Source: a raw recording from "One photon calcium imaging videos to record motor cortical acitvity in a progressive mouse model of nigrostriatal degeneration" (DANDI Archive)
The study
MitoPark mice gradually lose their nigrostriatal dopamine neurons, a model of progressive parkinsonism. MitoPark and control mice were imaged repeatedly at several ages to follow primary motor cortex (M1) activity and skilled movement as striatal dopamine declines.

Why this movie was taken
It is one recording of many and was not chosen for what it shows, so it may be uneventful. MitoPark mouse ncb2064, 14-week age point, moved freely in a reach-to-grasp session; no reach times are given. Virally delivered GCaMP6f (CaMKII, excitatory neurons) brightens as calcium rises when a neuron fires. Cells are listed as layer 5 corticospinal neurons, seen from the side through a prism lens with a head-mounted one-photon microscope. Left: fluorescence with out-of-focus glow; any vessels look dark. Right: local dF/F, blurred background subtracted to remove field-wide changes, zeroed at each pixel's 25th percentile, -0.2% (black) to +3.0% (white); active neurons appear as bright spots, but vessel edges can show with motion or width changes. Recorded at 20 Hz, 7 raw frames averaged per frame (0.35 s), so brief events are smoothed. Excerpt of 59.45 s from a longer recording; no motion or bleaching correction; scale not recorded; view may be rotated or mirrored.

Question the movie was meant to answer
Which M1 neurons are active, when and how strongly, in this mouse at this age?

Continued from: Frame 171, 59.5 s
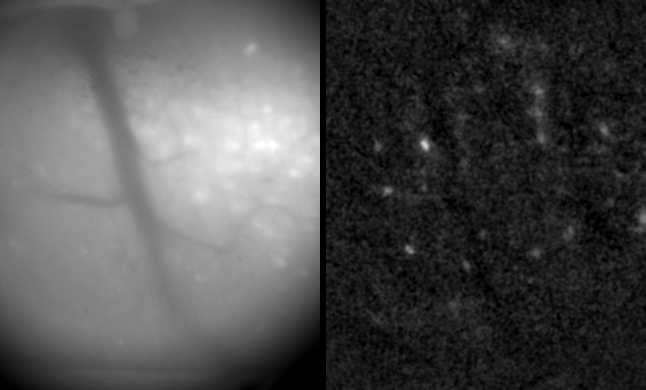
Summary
In M1, excitatory neurons integrate cortical and thalamic inputs. Corticospinal cells, as these are listed, send the result to the spinal cord. Spikes admit calcium, which GCaMP6f reports as a smoothed trace of recent firing.

Activity was sparse and kept changing hands. Two lower-vessel neurons were active at 0.0 s, then scattered cells fired in overlapping bouts, most widely around 2-4 s, until a lull at 15.7 s. Firing resumed by 16.8 s and paused again near 22.4-23.1 s. A neuron at the band's vessel-side edge dominated around 24.8 s, and two different band-edge neurons did so at 37.8 and 43.7 s. Between these, activity passed through the band's lower edge (30.1 s), mid-band (34.3 s) and lower vessel (39.9 s). After another near-lull at 46.2 s, the lower-vessel neuron that had led at 39.9 s probably fired three more bursts between 47.6 and 56.0 s, while cells across the vessel joined. At 59.5 s activity was spread among weaker cells and a few around the side branch. Vessel edges came and went throughout, mostly because the tissue moved by up to about a twentieth of the vessel's width.

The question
The movie answers this partly. It shows which cells were most visibly active and roughly when: the lower-vessel pair (0.0 s), three separate band-edge neurons (24.8, 37.8, 43.7 s), lower-edge cells (30.1 s), one recurring lower-vessel neuron (39.9, 47.6-56.0 s) and side-branch cells (59.5 s). With motion allowed for, typically about two of some 50 active sites stand out at a time, up to about nine near 3 s and almost none at 15.7 s.

Strength is only relative. The strongest signals reach the display ceiling, which hides their true peaks and early decay; raw fluorescence shows the lower-vessel burst at 50.4 s was about twice the one at 47.6 s. Background subtraction alters amplitudes, and spike counts are unknown. Motion makes weak band signals doubtful, especially at 0.0 and 30.1 s. Without reach times, no activity can be tied to movement. Two control mice of the same age differed severalfold from each other in active spots, one below and one above this mouse, so these counts say nothing about dopamine loss.

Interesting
1. Close neighbours sometimes fire in turn (14.3-15.4, 36.4-37.4 s), which could suggest different inputs or local inhibition. Across the clip, however, nearby sites were no more alike or opposed in timing than distant ones or time-shifted traces, so chance is enough for now. Confidence is moderate, with few close pairs in one minute. Motion-corrected cell extraction over the whole session would test it.

2. Particular neurons return. The lower-vessel cell burst at 39.9, 47.6, 50.4 and 56.0 s, and the neuron dominant at 37.8 s had fired at 33.6 s. About half the active sites came back after a pause of over 2 s. These cells may be more excitable or prefer a repeated movement. Recurrence at one place is fairly certain; the cause is not known. Aligning extracted traces to paw tracking across sessions, with littermate controls, would help.

3. Quiet cortex did not simply accompany stillness: the tissue moved more than usual during the 15.7 s lull, and active-cell number did not rise with displacement. Between 47.9 and 48.3 s the field shifted abruptly and stayed shifted for about 5 s, with the vessel slightly wider and darker than displacement predicts. A posture change, focus shift or small dilation could explain this. Confidence is low, because tissue motion is a poor proxy for behaviour; comparing it with behaviour video would separate them.

